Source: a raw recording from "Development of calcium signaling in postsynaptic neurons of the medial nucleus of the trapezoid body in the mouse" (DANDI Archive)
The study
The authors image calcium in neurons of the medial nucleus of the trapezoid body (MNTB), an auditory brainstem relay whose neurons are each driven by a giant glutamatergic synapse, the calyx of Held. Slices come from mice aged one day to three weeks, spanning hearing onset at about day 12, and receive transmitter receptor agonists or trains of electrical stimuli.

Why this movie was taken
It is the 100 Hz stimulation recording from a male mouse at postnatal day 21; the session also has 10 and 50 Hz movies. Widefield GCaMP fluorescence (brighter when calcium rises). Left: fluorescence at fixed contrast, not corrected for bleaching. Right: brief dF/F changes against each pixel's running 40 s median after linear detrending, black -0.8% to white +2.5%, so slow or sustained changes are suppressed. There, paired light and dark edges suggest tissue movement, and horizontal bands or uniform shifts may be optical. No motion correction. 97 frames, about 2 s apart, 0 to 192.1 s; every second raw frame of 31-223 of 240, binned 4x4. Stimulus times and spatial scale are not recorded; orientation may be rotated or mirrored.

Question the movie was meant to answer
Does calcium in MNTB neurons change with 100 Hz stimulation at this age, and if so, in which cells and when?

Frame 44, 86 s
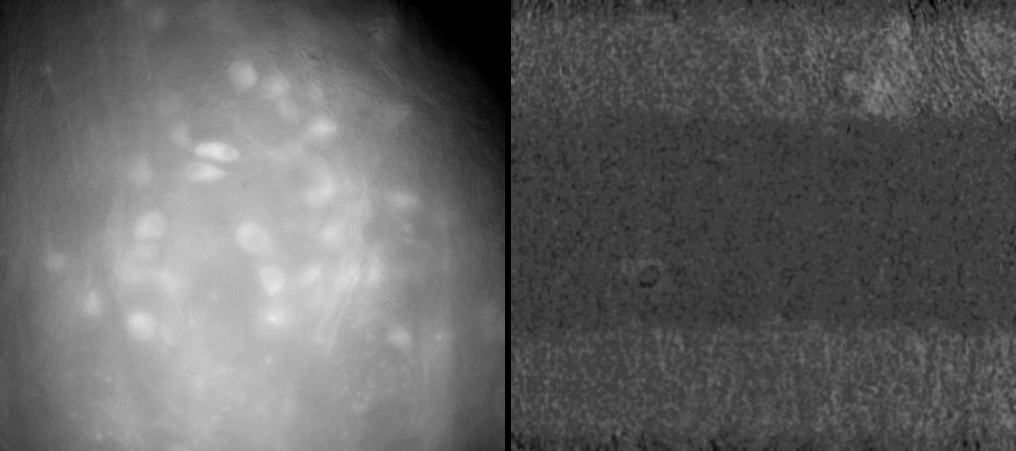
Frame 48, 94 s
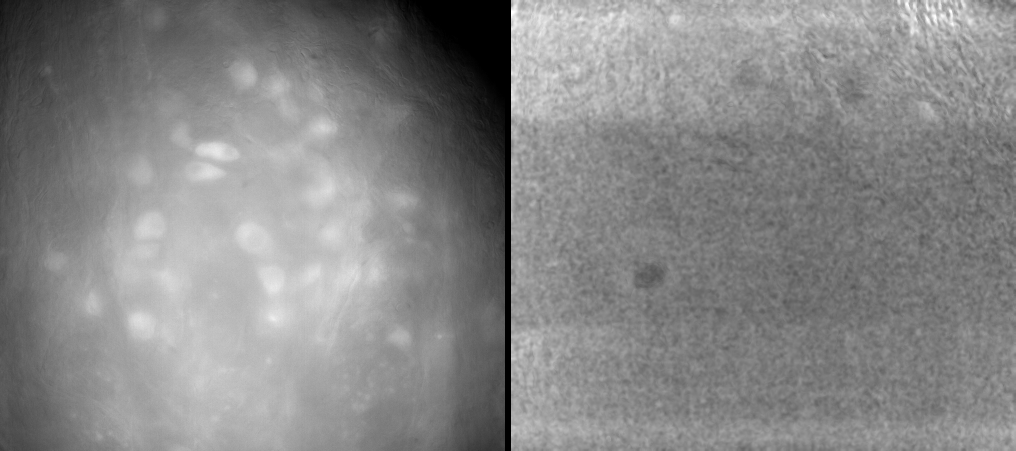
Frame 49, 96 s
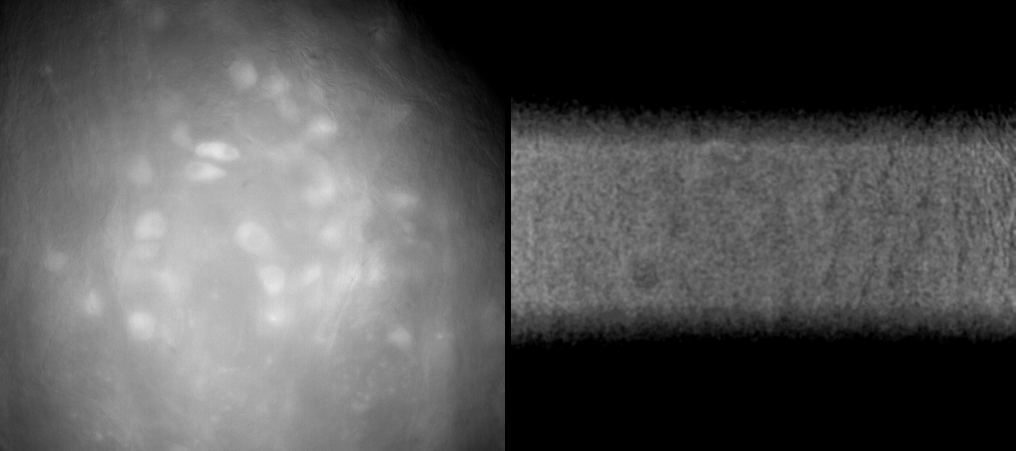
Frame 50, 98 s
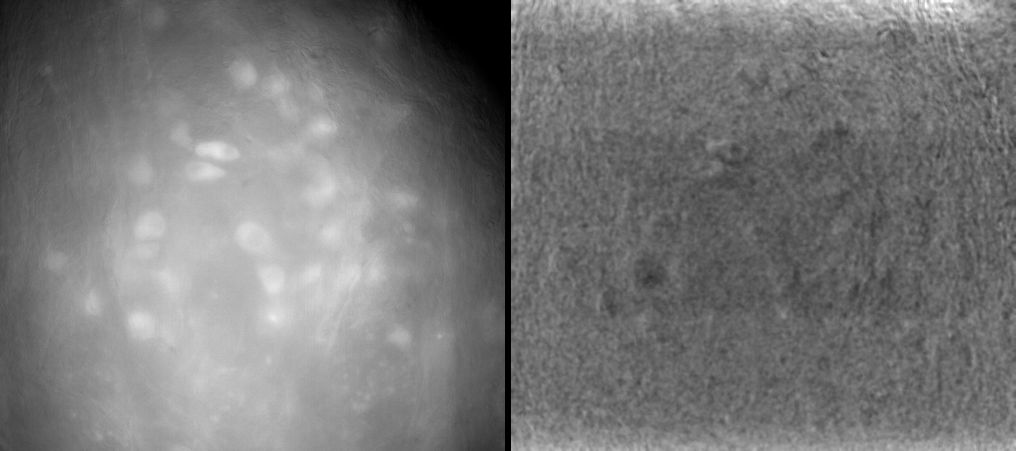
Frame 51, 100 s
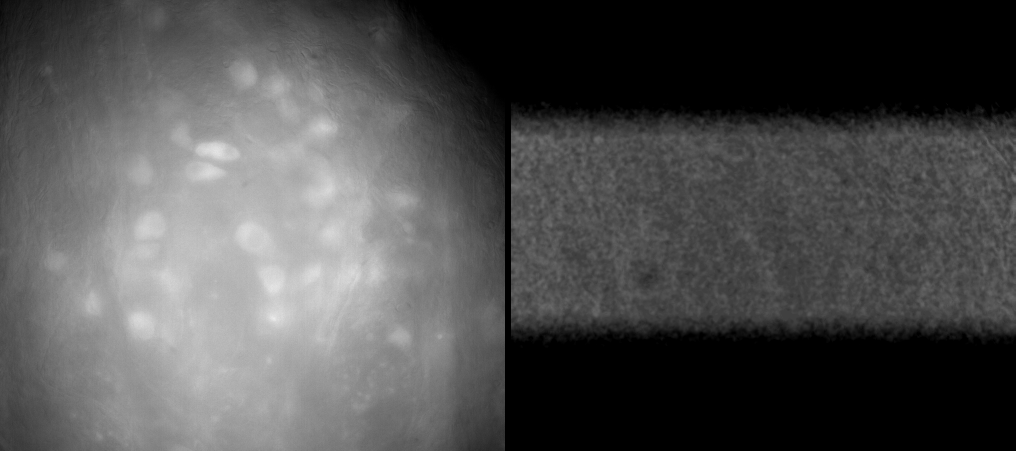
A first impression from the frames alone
One neuron loses nearly all its GCaMP fluorescence within about a minute while its neighbours keep their outlines. Seen: brightness above the haze holds until 72 s, then is about 77% at 78 s, 59% at 82 s, 44% at 86 s, 24% at 94 s and below 10% by 124 s, with no recovery. The adjacent soma stays outlined, so bleaching or a focus change of the whole slice explains it poorly. Inference: the one-way, slowing course fits cytosolic indicator leaking through a failing membrane. The cell sinking out of focus, or calcium falling from a high resting level, remain possible. It began before the probable train near 90 s, so the train did not start it. If resting-bright neurons in these P21 slices are partly dying cells, resting fluorescence and responder counts would both be biased.

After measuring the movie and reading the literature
Single brainstem neurons suddenly lose their green glow
In brain slices from one three-week-old mouse, three nerve cells in two recordings abruptly lost most or all of their glow within about a minute while neighbours stayed visible; dying cells leaking their indicator is the likeliest cause, but it was not tested.

What cannot be shown comes first: no red channel, propidium iodide or z-stack was available, so why the glow vanishes is untested.

What is seen is firm. One neuron in a P21 MNTB slice fades with all the others until 74 s, then breaks away (onset 75.6±0.2 s) and decays with a time constant of about 13 s (17 s against a local ring), with no visible rise before and no recovery by 192 s. One exponential fits only approximately. Six other somata keep a shape correlation of 0.96-0.99 at frame 62; this one falls to 0.65. The reader's percentages hold relative to the plateau; above local haze about a third remains at 124 s, so 'nearly all' is not established for this cell.

A dimmer cell in the same movie declines from 80.5 s, tau 17.0±1.1 s, to zero shape. In the AMPA recording of the same subject id, a bright neuron goes to background from 48.7 s, tau 12.8±0.2 s, about 100 s before the AMPA response. In all, 3 of 284 bright spots lost over 70% abruptly: 3 of 95 in this animal, 0 of 189 in four movies of other ids. The limit was chosen after seeing the results, and weaker losses occurred in three movies. One animal cannot say whether age matters.

Bleaching and drift alone do not explain it: light is shared and adjacent somata keep their outlines. Binning, sampling and the display filter could not remove one cell only, though widefield haze can supply the residual.

Leak or quenching in a dying neuron is the best account (about 70%). Two tests that might have strengthened it did not. The lost AMPA-movie cell shows no AMPA brightening (2.5% against 3.2% around it; median soma 8.2%), but 6 of 12 nearby spots are as unresponsive. A faint halo fitting outflow appears in 1 of 3 cells, and drift could add to it. A calcium fall in a living cell remains the main rival. The train probably came later, but its time is not stored and a link here is not excluded; the AMPA-movie cell had none.

The source paper, in the text read or searched, does not mention vanishing cells. The nearest paper opened, PMC11232372, links GCaMP-filled neurons in acute slices to propidium iodide uptake; PMC12034461 scores neuronal death by loss of fluorescent protein. What is left as new is a seconds-scale time course in three cells: a quality-control warning, modest as biology.

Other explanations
(1) Calcium falling from a sustained high level in a living cell, about 15%. For: GCaMP dims at low calcium; T keeps a residual; no calcium-independent channel. Against: A and U go to background; a sharp break with no recovery. The AMPA test does not exclude it.
(2) Soma moving out of focus, collapsing or shrinking, about 10%. For: drift during the event. Against: adjacent somata keep shape correlation 0.96-0.99, and no blurred disc replaces T. Collapse of one cell overlaps with death.
(3) Bleaching, <2%: illumination is shared and others fade only 10-20% in the interval. Photodamage as the cause of death is open.
(4) Acidification or other quenching without death, about 3%.
(5) Triggered by the train (a cause, not an alternative signal): times are not stored. Shifts near 88-98 s in movies 202, 227 and 242 suggest a later train than T (75.6 s) and U (80.5 s), but timing was not measured in this movie; movies 202 and 186 also step up at 80 s, so a link is not excluded. A had no train. Earlier 10 and 50 Hz trains remain possible stressors.

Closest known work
Nearest opened: PMC11232372: acute neonatal neocortical slices; GCaMP-filled, calcium-loaded neurons correlate with propidium iodide uptake, increase with incubation and do not join evoked activity. Same: acute slice, GCaMP, injured bright cells. Differs: P8-12 cortex, mostly spatial counts; passages read do not show seconds-scale GCaMP loss.
PMC12034461 (opened): loss ('quenching') of transgenic mRuby emission scores neuronal death. Same: vanishing fluorescent protein read as a dead neuron. Differs: hours to days, hippocampus/neocortex, constitutive red protein.
PMC10987646 and PMC6294780 (abstracts only): plasma membrane rupture in lytic death; not this preparation. PMC9313431 (abstract only): calcium deregulation in cultured neurons; not indicator loss.
Left as new: only the seconds-scale time course in 3 MNTB cells of one animal.

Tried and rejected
Drift and focus: registered, rejected as sole cause. Bleaching: rejected. Saturation: none at T. First automated scan used a loose rule that flagged motion and train responses in other movies, so it was not used for counting. Second scan: 43/54/28/66/41/52 spots in movies 186/242/202/227/183/185; the 70% limit was set after seeing the results. Above 35% it gave 2/1/6/0/0/11; those from 35 to 53% (1 in 242, 6 in 202, the rest in 185) were not counted because of drift, low contrast or train- or AMPA-related change, but slower or partial losses among them are not excluded. Late AMPA-movie losses were not counted because the field blurs. Halo: 1 of 3. AMPA response at A: not discriminating.
Processing: registration and fits used the left panel, not the running-median panel, so that filter did not make the event. Binning, 8-bit gamma (direction assumed) and every-second-frame sampling can change percentages and hide a rise shorter than 2 s (6 s for A), but not remove one cell only. Widefield projection superposes depths, so it can explain residual light and leaves depth unresolved. The excerpt ends at 192 s, so later recovery is unknown. Raw frames and the 10 and 50 Hz movies were not available.

